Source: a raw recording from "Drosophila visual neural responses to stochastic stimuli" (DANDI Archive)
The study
The authors image neurons of the motion-detection circuit in the optic lobe of living fruit flies during visual stimulation, and alter single cell types to ask how the timing of excitatory and inhibitory inputs sets the speed tuning of motion detection. Direction-selective T4 (light edges) and T5 (dark edges) cells are read out; T4 gets excitation from Mi1 and Tm3 and inhibition from Mi4 and the amacrine cell CT1.

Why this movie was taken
One of many recordings comparing manipulated flies with controls. This female has CT1 synapses blocked by tetanus toxin (T4T5_GC6f_CT1_TNT); T4 and T5 express GCaMP6f, brighter as calcium rises. Left: fluorescence, fixed contrast. Right: dF/F against each pixel's 25th percentile, black -29.6%, white +303.3%. The clip is the first 780 of 12762 raw frames, 4 averaged per frame: 195 frames, 0-59.69 s, about 0.31 s apart if the stated 13 Hz is right (the series header says 3 Hz). Smoothed by 1 px; apparently already motion-corrected, so black margins and jumps can occur; stripes or uniform flicker are probably stray stimulus light. Stimulus content and times, scale and orientation are not recorded. Not chosen for its content; may be uneventful.

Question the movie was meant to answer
How does T4/T5 calcium vary over time and across the field during a visual-stimulus session in a fly with CT1 output blocked?

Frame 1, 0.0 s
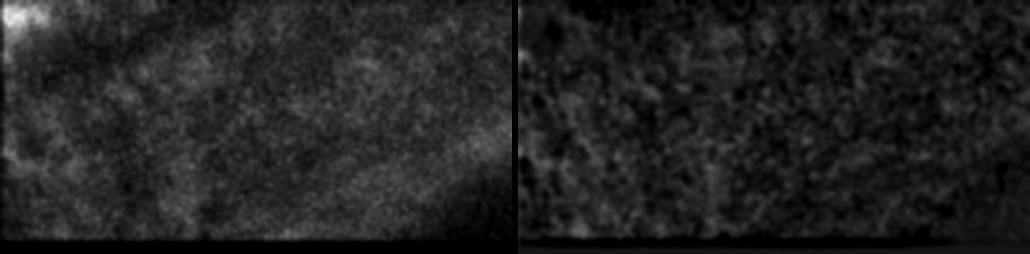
T4 and T5 are the fly's first direction-selective neurons. T4 dendrites sample neighbouring columns in the medulla and T5 dendrites do so in the lobula, while both send axons to the lobula plate, where four layers each collect one preferred direction. In T4, Mi1 and Tm3 excite the middle of the dendrite, and Mi4 and CT1 inhibit one flank. Motion in the null direction should reach that flank first, so inhibition meets the excitation and cancels it; in the preferred direction it arrives late and probably cuts the response short. CT1 is one giant cell with a terminal in each column, and it makes more synapses onto T5 than onto T4 (PMC6338461). Here tetanus toxin cleaves synaptobrevin in CT1, blocking its transmitter release. T4 keeps Mi4 and other inhibition, but T5 loses the inhibitory partner usually listed among its main dendritic inputs (PMC12548851), so the two types need not be affected equally.

At present the T4/T5 processes appear to be near their own baseline. GCaMP6f gives a dim, diffuse glow through the neuropil, fading at its edge into unlabelled space, and dF/F is low everywhere, with fine grain that is mostly photon noise. The bright patch at one corner shows little dF/F, so it probably reflects dense labelling or high resting calcium rather than a response. Which neuropil layers lie in this plane cannot be told.

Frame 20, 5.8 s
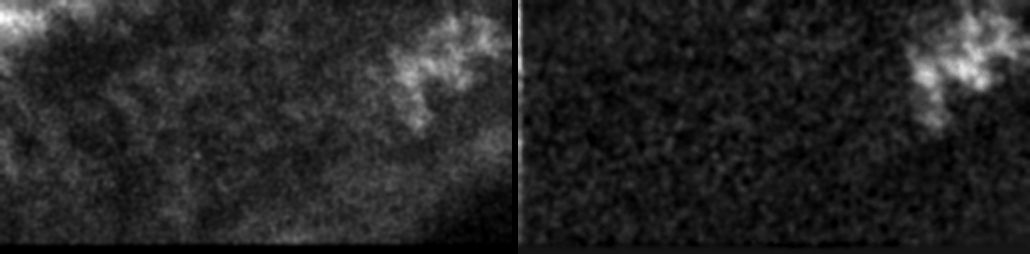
A group of neighbouring T4/T5 processes has just had a large calcium rise, absent at 4.9 s, weak at 5.2 s and strong by 5.8 s, while the rest of the neuropil stays near baseline. Its knobbly outline would suit clustered axon terminals or dendrites. Since T4/T5 projections are retinotopic and sorted by preferred direction, these cells probably share a patch of visual space, a direction, or both, and were driven together, for example by an edge. The tissue hardly moves here, so this is not a focus change.

An earlier rise was weaker at its peak but covered about twice the area. It began at 0.6 s as scattered bright processes in the part of the neuropil farthest from the border, overlapped at 0.9 s with a broad rise nearer the border, and by 1.2 s had left its starting place altogether. A knob with a short neurite stood out at 1.2–1.5 s, and all of it had faded by 2.5 s. This shift across the field could follow a stimulus moving over the retinotopic map, or a flash reaching two groups with different delays.

The two episodes recruited largely different processes, so neither is a global rise in excitability. Without stimulus times or a control fly, neither response can be attributed to CT1 silencing.

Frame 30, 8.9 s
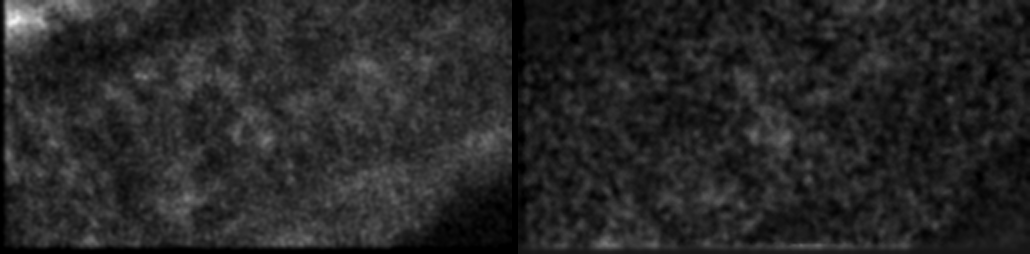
The driven T4/T5 group has returned to rest: its calcium is clearly lower by 6.5 s, only traces remain at 6.8 s, and nothing stands out from 7.4 s on. A fall spread over roughly a second fits the drive ending, for example as an edge leaves their receptive fields, followed by calcium extrusion and GCaMP6f unbinding. So with CT1 output blocked, these cells do not stay locked in a high-calcium state. Whether Mi4 or other inhibition helped end the response cannot be told.

The knobs fade unevenly. Those farther toward the neuropil edge hold up best at 6.5 s, yet one at the opposite end outlasts its neighbours at 6.8 s, so there is no clean sweep across the map.

A separate small cluster rises weakly at 6.8 s and is largely gone by 7.4 s. At 8.9 s a faint rise appears in mid-neuropil, possibly another group being recruited, but the tissue shifts in the same frame, so it remains tentative.

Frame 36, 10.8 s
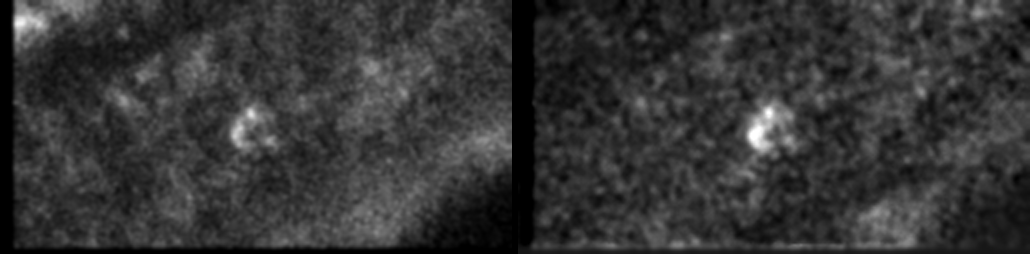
A small, compact set of T4/T5 processes in mid-neuropil is now strongly active and stays so. Their calcium is faint at 9.2 s, outlines a ring by 9.5 s, is strong by 9.8 s and remains high through 10.8 s. The tentative rise at 8.9 s lay at the same place, so it was probably the weak start of this response.

The knobbly ring around a dim centre could be one branching terminal or a few neighbours curled around an unlabelled process; a soma with a dim nucleus is less likely inside neuropil. Its centre looks fuller at 10.8 s, but the tissue has shifted.

A separate cluster flares at 9.5 s and has mostly faded by 9.8 s. Since GCaMP6f can fall that quickly here, the ring's plateau probably reflects continuing calcium entry, from sustained or repeated drive. Weakened inhibition could prolong it, but one unaligned response cannot show that. The weak rise near the neuropil edge may be partly motion.

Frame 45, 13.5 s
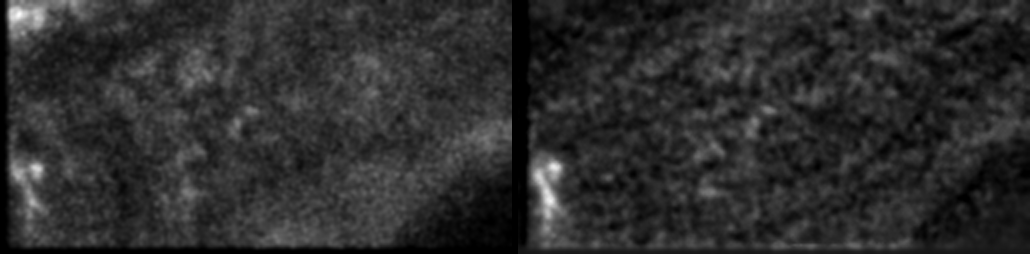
Activity passes from the ring to other T4/T5 processes, though not in one clean step. The ring's calcium stays raised through 12.0 s, is weak by 12.3 s, brightens again briefly at 13.2 s, and only fragments remain at 13.5 s, so even this prolonged response ends with CT1 output blocked. A thin neurite joins or passes the ring at 11.1 s, which favours a branching arbor over a soma.

A neighbouring group is faint at 12.6 s, bright at 12.9 s and mostly gone by 13.5 s. It is not simply the ring displaced by motion, because part of the ring remains beside it. As it dims, a knob on a stalk, probably a terminal and its neurite, takes over farther along roughly the same direction: it is faint at 12.9 s, clear by 13.2 s and strong at 13.5 s.

This order would fit an edge crossing the retinotopic map. However, a cluster on the ring's opposite side is bright at 11.1 s, after the ring, and the ring's brief return is out of sequence, so there is no single clean sweep. Separate local stimuli, or spontaneous activity, remain possible. A broad, diffuse rise around 11.1 s may be partly motion.

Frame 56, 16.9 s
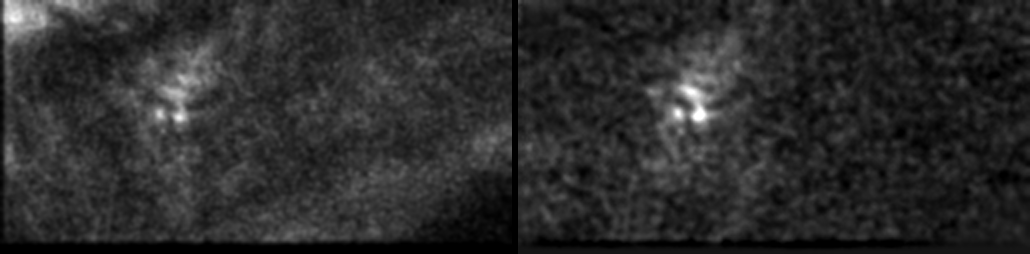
A new set of T4/T5 processes is now strongly active, after the whole neuropil had briefly gone quiet. Nothing stands out at 16.3 s, the set is half-way up at 16.6 s, and by 16.9 s two compact knobs and a short branch are bright, with a weaker haze spreading to one side. The knobs are probably terminals or varicosities with strong calcium entry, and the haze could be finer, weakly driven or out-of-focus neurites. A rise within about 0.6 s from so low a background suggests that a shared input recruited them together, though spontaneous activity is possible.

The knob and stalk stay active through 14.2 s, when processes nearby along the field edge also rise. Both are weak by 14.8 s, but these edge processes brighten again at 15.1 s, together with a distinct patch on the far side of the neuropil, before both are largely lost by 15.7 s. Two distant groups rising in the same 0.3 s suggests a common event, although the neuropil border brightens too and tissue motion may contribute.

The quiet interval shows that dF/F returns to baseline with CT1 output blocked, so these cells are not continuously responding. Whether that baseline is itself raised cannot be told.

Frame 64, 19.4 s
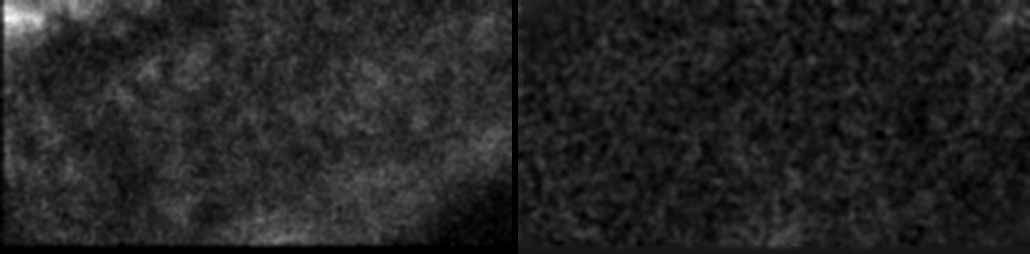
The T4/T5 set active at 16.9 s has been released from its drive, and after a brief hand-over to neighbouring processes the neuropil is quiet again. Calcium in the knobs and branch is already lower at 17.2 s and gone by 17.8 s, so this response is a short pulse, unlike the ring's plateau. As the knobs dim, the haze weakens on one side and a faint rise appears on the other, so the weakly driven neurites are not simply following the knobs; their input probably arrived at a different time.

By 17.8 s a short row of beads next to the lost knobs is weakly active. It persists at 18.2 s and is essentially gone by 18.5 s. Beads along a line suggest varicosities of one neurite or terminals in adjacent columns. The order could reflect an edge moving across the map, but two steps do not establish a direction.

The faint rises at the field margins at 19.4 s may be motion. The quiet at 18.5–19.1 s again shows a full return to baseline with CT1 blocked, though not how high that baseline is.

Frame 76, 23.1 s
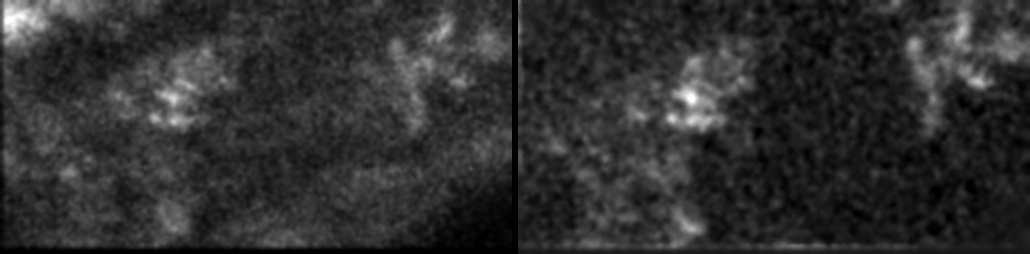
Two widely separated groups of T4/T5 processes are now active together, and the first is a repeat: the branched, beaded processes that responded at 5.8 s are driven again in nearly the same pattern. They are weak at 22.2 s, strong by 22.5 s and still active at 23.1 s, when their stem has dimmed and neighbouring processes have joined. The second group, across the neuropil, is silent at 22.5 s, rises at 22.8 s and is bright by 23.1 s. It lies where the knobs and branch pulsed at 16.9 s, with weaker activity around it and in a knob farther off. The same arbors responding as units on separate occasions suggests fixed receptive fields entered again by a stimulus. The quiet tissue between the groups argues against a global rise or stray light.

The groups could view different parts of space, reached in turn by a moving pattern, or belong to different direction layers. Without CT1, null-direction motion might recruit extra cells, but this co-activation alone cannot show that.

Earlier, a single knob was active at 20.0–20.6 s, with a wider haze around it and toward the field margin that was strongest at 20.3 s. It was weak by 20.9 s and silent by 21.2 s, so the strong responses again start from baseline.

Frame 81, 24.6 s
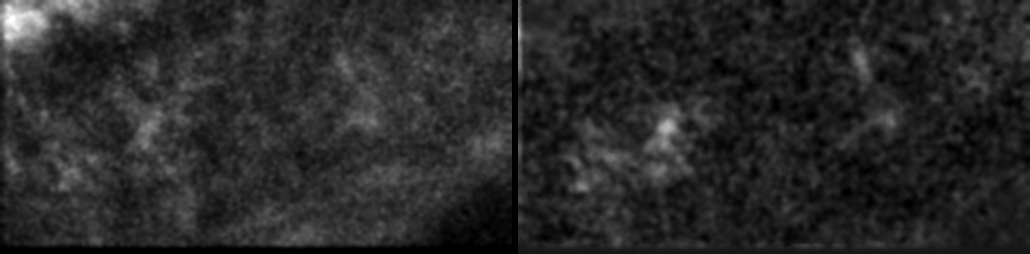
Both T4/T5 groups are losing their drive, but not in step. The later-recruited group still gains calcium to 23.4 s, when its cluster resolves into a sharp branched process with a knob beside it, probably one or a few arbors with strong calcium entry. The branches dim at 23.7 s and are lost by 24.3 s. A knob on one flank behaves differently: it gains calcium as the branches fall, reaches its high level at 23.7 s and is still bright at 24.6 s, with diffuse activity in the neurites beyond it. The first group loses its stem by 23.7 s, keeps processes nearest the field margin through 24.0 s, and is nearly quiet by 24.3 s.

Within each group, activity thus shifts toward one flank, as a moving edge could produce, but the two shift roughly away from each other. A single edge crossing one uniform map would not easily do that; separate local stimuli or different layers could. Tissue motion is slight here and unlikely to create these shifts.

A faint strand and patch at 24.6 s, between the groups, may be the next recruitment. Most of the strong response again decays within about a second despite CT1 block, while the flank knob shows that some processes are driven later and longer.

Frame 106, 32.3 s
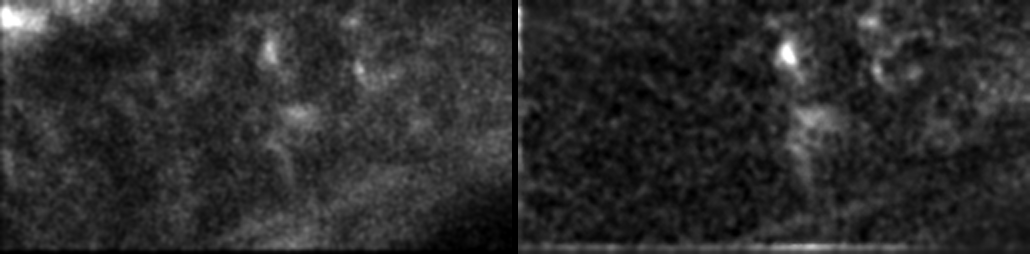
Activity is passing between neighbouring T4/T5 processes in the clearest order so far. The faint patch at 24.6 s was indeed the next recruitment: it peaks at 25.5 s as a strong arched cluster and has largely faded by 26.5 s, while the older group is silent. By 27.1 s an adjoining ring with two bright knobs has taken over. Weaker groups follow progressively farther across the neuropil from 27.7 to 29.8 s. This order fits an edge crossing the retinotopic map, but the steps are uneven and separate local stimuli remain possible.

In parallel, T4/T5 processes at the opposite corner are driven for a third time. A strand there, present from about 26 s, grows by 28.3 s into a broad beaded cluster that overlaps the group active at 5.8 and 22.5 s. It holds until about 29.5 s, longer than before, and is a fading haze by 29.8 s. Repeated recruitment of the same patch suggests a fixed receptive field, and its overlap with the other sequence makes one edge on one map too simple an account.

Only a short process and faint haze stand out at 31.1 s. A knob that first appears at 31.7 s is strong by 32.0 s, and by 32.3 s a hazy patch with a tapering neurite and a weaker branched group are active too.

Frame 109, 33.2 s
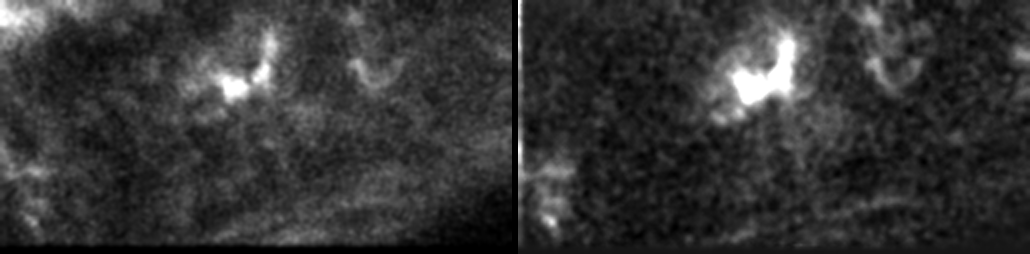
One local group of T4/T5 processes is being driven much harder, while a neighbouring group loses its drive. The strong knob from 32.3 s shows a thin neurite at both ends by 32.6 s, so it is probably a varicosity. A second knob and surrounding haze appear at 32.9 s, and by 33.2 s both belong to a thick, bent, very bright process. The tissue shifts at 32.9 s, so focus may contribute, but motion alone is unlikely to explain so large a rise.

The first knob stays active as the second joins, so this is spreading recruitment rather than a hand-over. Calcium could be filling more of one arbor, or neighbouring terminals could be joining under shared input; narrowing between the bright parts leaves both possible. Meanwhile the hazy patch and its tapering neurite fade steadily, and the cup-shaped branched group stays moderately active.

A distant beaded cluster emerges at 33.2 s, so separate drives again overlap. Whether CT1 block enlarges this response cannot be told without a control.

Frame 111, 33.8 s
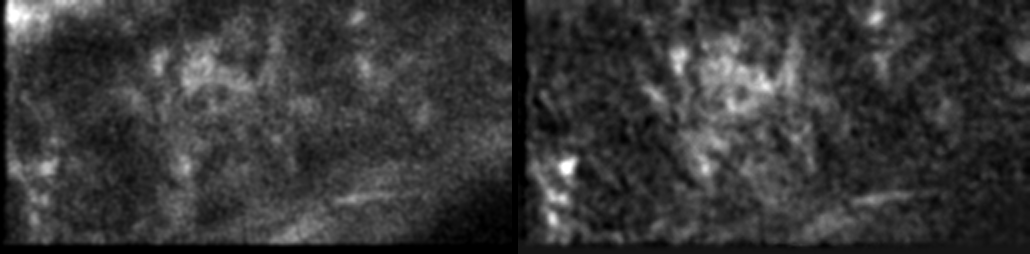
The strongly driven T4/T5 group is losing its concentrated peak, but its activity is spreading rather than ending. The thick, bent process is thinner at 33.5 s, when a looped, beaded extension stands out beyond one end, and calcium at its brightest knob has fallen to about a third by 33.8 s. Over the same 0.6 s the share of the field with clear activity grows from about 16% to 24%, and much of the central territory is still strongly raised as a patchy mosaic. A separate knob on one flank, absent at 33.2 s, is strong at 33.5–33.8 s, and a cluster deeper in the neuropil emerges with it. Many moderately driven arbors have therefore replaced a few very strongly driven ones. A broad or moving stimulus reaching neighbouring receptive fields could do this, as could several separate inputs.

A tissue jump at 33.8 s blurs the pattern, and a neurite near the neuropil border sharpens, so a focus change probably exaggerates the loss of the bent process. Its dimming before that jump supports a real local calcium fall.

Elsewhere the cup-shaped group breaks into fading fragments while a knob near it stays active. The distant beaded cluster strengthens by 33.5 s and remains active, so the groups are still driven on different schedules.

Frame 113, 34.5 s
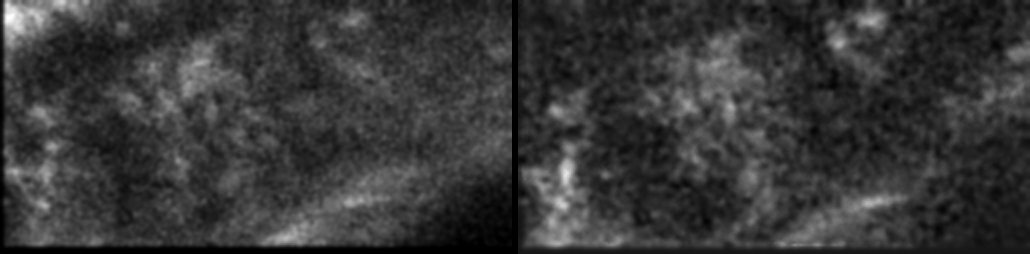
T4/T5 activity reaches its widest extent of the movie so far at 34.2 s and then begins to fall, staggered across the central group. At 34.2 s about 27% of the field is clearly active: processes on the side away from the flank knob have dimmed, but a compact, patchy core, the flank knob and processes deeper in the neuropil are all active, and the deep ones are at their strongest. This broad pattern outlasts the tissue jump just before it, so it is not a motion artefact. By 34.5 s the core has sunk to diffuse haze, the deeper processes are weaker and the flank knob is no longer distinct. Early loss on one side with late gain in deeper tissue fits a stimulus moving over the map, though only loosely, because the flank itself does not go on to respond more strongly.

The distant beaded cluster keeps its drive: its beads join into a branched chain at 34.2 s, probably linked varicosities, and a small patch beyond it lights up at 34.5 s. Across the neuropil, a second knob appears beside one that was already active. Calcium therefore falls locally while other groups remain driven, so release is not a tissue-wide event.

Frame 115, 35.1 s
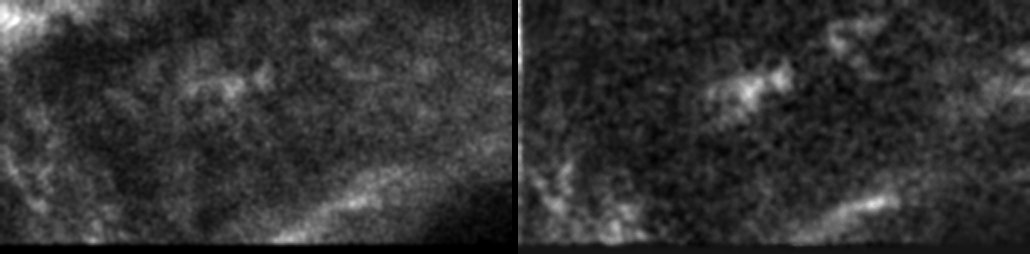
A fresh T4/T5 response has started in the central region, right after the previous one ended. The diffuse haze drops close to background by 34.8 s, leaving a faint spot. By 35.1 s a compact process is strongly active around that spot, with a separate knob at one end and weaker neurites on its other side. Calcium this strong within about 0.3 s suggests a new bout of synaptic drive. The same arbors may be re-driven, or interleaved neighbours with another preferred direction recruited. The tissue is still shifting, so focus may sharpen the onset, but the old haze was not this bright.

The distant beaded group passes its activity along: its chain weakens while the small patch beyond it brightens at 34.8 s, and both are fading by 35.1 s. Across the neuropil, the paired knobs give way to an arc and then a dimmer hook, which may be partly focus. The neurite near the neuropil border stays bright, reflecting sustained calcium or a lasting shift in position.

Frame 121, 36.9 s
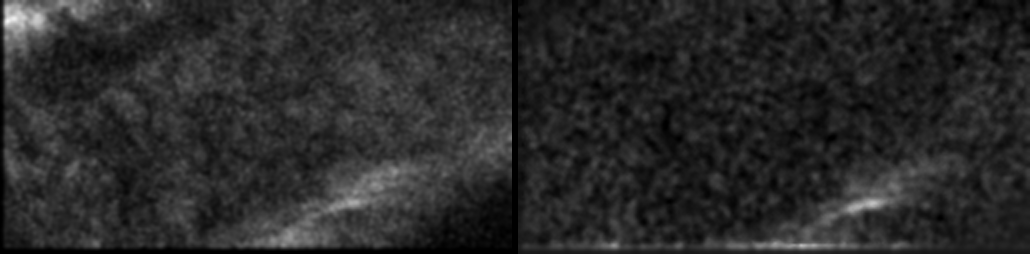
All the T4/T5 groups have now lost their drive, and the neuropil is quiet after several seconds of overlapping responses. The central group's new response is a short pulse. Its weaker side neurites drop out by 35.4 s, leaving two bright, linked knobs that dim into separate spots by 35.7 s. One knob outlasts the other at 36.0 s, and only traces remain at 36.3 s. This decay over about a second fits calcium clearance and GCaMP6f unbinding once synaptic input stops. The strongest processes stay visible longest, so the narrowing need not mean a travelling edge.

The hook-shaped and distant beaded groups fade mostly by 35.4 s, and diffuse activity at the far margin lingers to about 36.0 s. Such near-common silence across groups that had been driven on different schedules would fit the end of a stimulus that had been passing over them all. dF/F again returns to baseline despite CT1 block.

The neurite near the neuropil border alone stays bright, so displaced tissue now seems likelier there than the sustained calcium suggested earlier.

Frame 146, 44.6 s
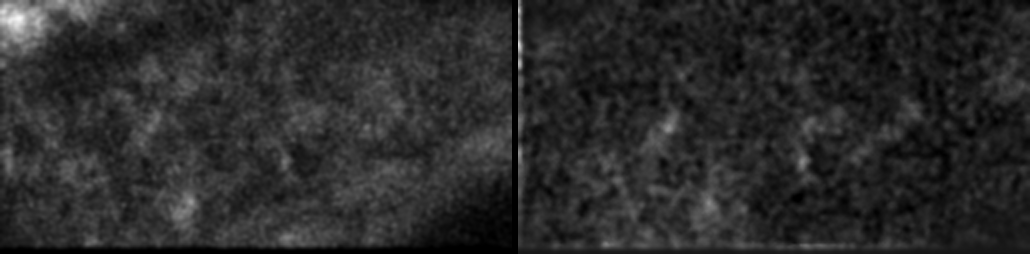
The T4/T5 groups stay mostly quiet for a few seconds, then are driven again in a sparse, uneven way. Two weak patches in mid-neuropil at 39.1–39.4 s are gone by 40.6 s, when a tapering process at the field margin is at its brightest instead. It is faint by 42.2 s, so calcium probably rose and fell there, although drift may have helped bring it into view.

The main response begins at 42.2 s in two places. A mid-neuropil process and a knob in line with it are clear by 42.5–42.8 s, while a cluster nearer the beaded margin, where the flank knob held on at 24.3–24.6 s, is still gaining. By 43.4 s that forked, knobbly cluster and an elongated patch beside it are strongly active, with haze between them, and the mid-neuropil process is fading; it is silent by 43.7 s. Activity thus moves from one group to its neighbour, as a moving edge could produce, with considerable overlap. The forked cluster falls to under half by 44.0 s, and a narrow remnant brightens slightly at 44.3 s.

At 44.6 s a short process and faint strand across the neuropil become active, so drive shifts back the other way and no single sweep is demonstrated. The neurite near the border fades gradually across all these events, supporting slow tissue drift over sustained calcium.

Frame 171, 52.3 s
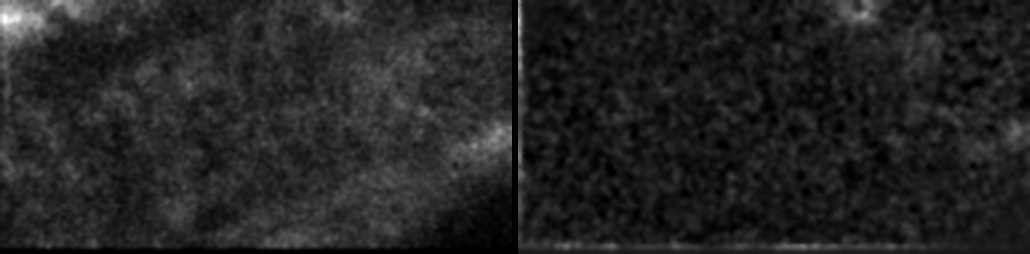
The short T4/T5 process at 44.6 s was the start of a larger response. It grows through 45.5 s and by 45.8 s is an elongated neurite in line with a patch and a knob, probably one branching arbor or adjacent arbors under shared input. The patch and neurite lie where a similar patch and tapering neurite were active at 32.3 s, so the same arbors have probably been driven again. A remnant of the older group stays active nearby, and a weaker cluster at the far margin joins at 46.2–47.1 s. By 47.1 s the main group keeps only faint calcium.

A separate group then gives a clear, short pulse: absent at 47.4 s, it rises at 47.7 s, peaks at 48.0 s as a compact, branched process with haze around it, and is down to a faint trace by 48.6 s. Nothing stands out at 49.2–49.8 s.

From 50.2 s a compact cluster at the field margin becomes active, with haze in adjoining neurites. It stays high for about two seconds, far longer than the pulse before it, and is weaker by 52.3 s. A strand and small knob toward the neuropil border are active at 51.4–52.0 s, next to it in time. These distant onsets after quiet gaps fit fresh local inputs better than one continuing sweep.

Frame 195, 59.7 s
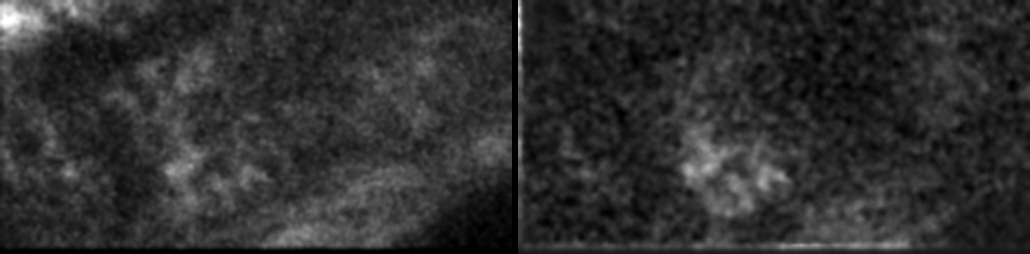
Further rounds of local drive reach the T4/T5 processes, with a near-quiet gap before the last. The margin cluster fades to a trace by 53.8 s, and a small cluster near the neuropil border is active from 54.5 s and holds until about 56.3 s. By 56.0 s a forked mid-neuropil group and a separate knob are strongly active with it. The forked group is almost silent by 56.9 s, while the knob stays bright to 57.2 s and leaves only a trace at 58.5 s. Since both use the same sensor, the knob probably received longer or later calcium entry. As the knob fades, another compact process, deeper in the neuropil, gives a brief pulse: faint at 57.5 s, bright at 57.8 s and almost gone by 58.5 s.

After near-silence at 58.8 s, a small patch reappears at 59.1–59.4 s, and at 59.7 s a broad ring of knobs with surrounding haze is active around it, probably several neighbouring arbors under shared input. Weaker brightening along the neuropil border may be tissue shift.

Throughout the minute, responses stay mostly local and brief and return to baseline, so CT1 block leaves T4/T5 excitable but not continuously responding. Whether direction or speed tuning is altered cannot be told here.

